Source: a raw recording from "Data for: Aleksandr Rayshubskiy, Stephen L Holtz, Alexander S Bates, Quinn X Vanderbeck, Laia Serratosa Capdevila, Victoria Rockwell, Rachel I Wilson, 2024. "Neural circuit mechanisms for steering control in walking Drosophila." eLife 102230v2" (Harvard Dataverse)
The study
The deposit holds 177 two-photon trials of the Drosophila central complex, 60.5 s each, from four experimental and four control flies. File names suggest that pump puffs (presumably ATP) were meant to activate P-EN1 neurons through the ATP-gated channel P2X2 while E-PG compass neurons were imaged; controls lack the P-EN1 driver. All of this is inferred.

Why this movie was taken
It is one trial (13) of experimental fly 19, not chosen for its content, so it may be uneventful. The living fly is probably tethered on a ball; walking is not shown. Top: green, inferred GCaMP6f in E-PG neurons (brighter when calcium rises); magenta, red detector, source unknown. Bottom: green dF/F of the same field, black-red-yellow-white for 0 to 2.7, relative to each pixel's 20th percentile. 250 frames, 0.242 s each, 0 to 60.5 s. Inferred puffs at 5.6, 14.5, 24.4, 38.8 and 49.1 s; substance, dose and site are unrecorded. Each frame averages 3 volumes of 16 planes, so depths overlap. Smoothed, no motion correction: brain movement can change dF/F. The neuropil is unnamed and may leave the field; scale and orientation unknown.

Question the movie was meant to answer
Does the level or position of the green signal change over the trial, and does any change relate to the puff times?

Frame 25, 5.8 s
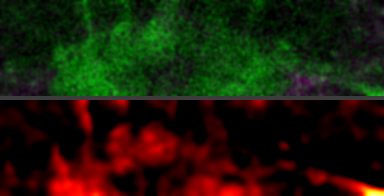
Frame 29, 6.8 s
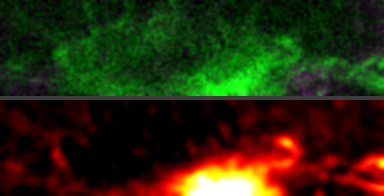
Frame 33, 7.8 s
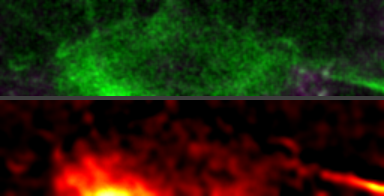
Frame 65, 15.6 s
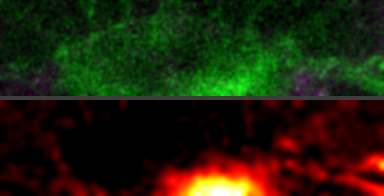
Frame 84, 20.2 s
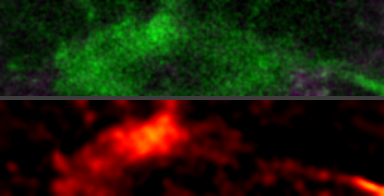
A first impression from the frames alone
The post-puff bump goes to nearly one sector whatever its starting place. Frames: within about a second of all five inferred puffs, strong activity stands low on the far flank (6.8, 15.6, 25.8, 39.6, 50.1 s). It started from the fading first flank, weak scattered patches, the crown, the low first flank and almost nothing. Established: a turn should rotate the bump from wherever it was, so start and end positions should covary. Inference: a fixed end point suits a puff exciting one local set of P-EN1 cells, so the input sets the bump's place rather than adding a fixed rotation. Limits: the field edge cuts the peak, the fourth response sits nearer the midline, and weaker unpuffed visits to this sector occur.

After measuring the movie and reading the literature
Puffs send fly compass activity to one spot
In one fly, all five puffs meant to excite turn-signalling neurons made the activity patch in the brain's compass appear at nearly the same place, which the study's own methods section already describes.

The fly's compass is a ring of E-PG neurons with one patch, or bump, of activity that marks heading. P-EN1 neurons push the bump round when the fly turns. Puffs, presumably of ATP, were meant to excite P-EN1 cells carrying an ATP-gated channel. Two tests of the proposed cause cannot be run on these files: moving the pipette, and recording P-EN1 cells or walking.

What is seen is clear. In 5 of 5 puffs the bump ends on the low right flank, at 22-58 image degrees, from starts of 179-287, within 0.65-1.18 s. Random times rarely match this (0.0025; 0.032 with the puff spacing kept). The clustering survives moving the ring centre and using a fixed time window, though the angle itself shifts. Red-channel shifts are under a pixel, so brain motion does not explain it.

Placement rather than rotation is less firmly shown. Four of the five starts are alike, so only puff 3 separates the two. Trial 2 of the same fly helps: 4 of 5 puffs go to the same flank, and the nine jumps together give an end-on-start slope of -0.07 +/- 0.16. Adding the failed puff makes the peak-picked slope 0.53 +/- 0.58, which decides nothing; a fixed-window measure of all ten gives -0.14 +/- 0.14. In fly 17, 3 of 4 puffs agree. Fly 22 agrees in 4 of 4, but its bump was at that flank already or nearly absent, so it is not a test. In all, 16 of 18 puffs in three flies reach the usual flank. One control shows 0 of 12, with a dim far flank; the no-puff movie was unusable.

Against: unpuffed activity on the flank reaches 1.33, not far below the weakest puff response of 1.83; the fourth response is split along the cut-off bottom edge; trial 2 has several pixels of motion.

The authors already say it. Their Methods report that in a given experiment the bump tended to jump to the same location in every trial, that puffs were hand-timed to make jumps large, and that the pipette lay in the bridge near glomerulus 4. Hand timing also means the starts were chosen, which weakens any test of independence. That a fixed pipette excites a fixed local set of P-EN1 cells is inference from that record.

Depth and time averaging could not create a puff-locked fixed end, but could make a quick slide look like a replacement, so I claim no route. The effect is real and already in the source (PMC12279373); only the per-puff numbers are added.

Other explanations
1. Fixed-angle rotation from any start: about 8%. For: four of five main starts lie within 27 degrees and cannot tell the two apart; the all-ten peak-picked slope does not exclude it. Against: puff 3; scattered displacements; slope near 0 in the nine jumps and in the fixed-window all-ten test.
2. Selection by the experimenters: a modifier. They timed puffs by hand to get large jumps, so starts were chosen away from the end and are not independently sampled. It cannot make the end constant by itself.
3. Spontaneous movement or a real turn to a favoured heading: about 3%. Against: half-rise within 0.53 s of all five main-movie puffs, control 0 of 12. For: unpuffed visits of 1.33 (main) and 1.47 (trial 2, 2 frames above half); fly 22 has 7 unpuffed frames above half. Walking not shown.
4. Brain motion or focus: under 1% for the main movie. Trial 2 does move: 95th percentile 4.3 px, post-puff mean -1.25 px against -0.64; too small to move a bump across a ring about 230 px wide, but it adds error.
5. Direct ATP action on E-PG cells: under 1%, from the control and the paper's controls.
6. True peaks scattered below the field: partly open in the main movie. Trial 2 shows more of the ring and its four jumps fall at 28-67 degrees.

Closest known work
PMC12279373 (opened): the same data and the same statement. Left as new: only per-puff start and end phases for 18 puffs in four movies, a measurement of what the authors describe.
Green et al. 2019, cited there for the procedure and for bump jumps: an id from memory, PMC7688015, was not in the open collection, so whether it reports a fixed end is unverified.
Green et al. 2017, tried as PMC6320684: not available; a lead only.
PMC5440168, Turner-Evans 2017 (abstract only, not opened): neurons encoding heading and angular velocity; no fixed end in the abstract.
PMC10881397 (opened passages): ATP/P2X2 in the bridge, but in PFL2 cells with behaviour as output.
PMC10881393 (opened passages): no P2X2 match.

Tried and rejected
Motion: no puff-locked shift in the main movie; trial 2 moves by several pixels. Puff dye: red patch after/before 0.97-1.05 in the main movie, no consistent rise; 0.90-1.09 elsewhere. Clustering tests that failed: trial 2 end resultant 0.588, shift chance 0.23, because the failed puff keeps the old bump; fly 17 shift chance 0.17. With a fixed 0.6-1.25 s window all ten fly 19 puffs give end resultant 0.96 against displacement 0.74. Slope with all ten and peak picking: 0.53 +/- 0.58. Angles depend on the chosen ring centre. Fly 22 end resultant 1.000, but only part of its ring responds, so it cannot test placement. Control phases are mostly noise or a left-flank signal. Trial 11 unusable. A folder other5 was present but was not a movie I opened, so I did not use it.

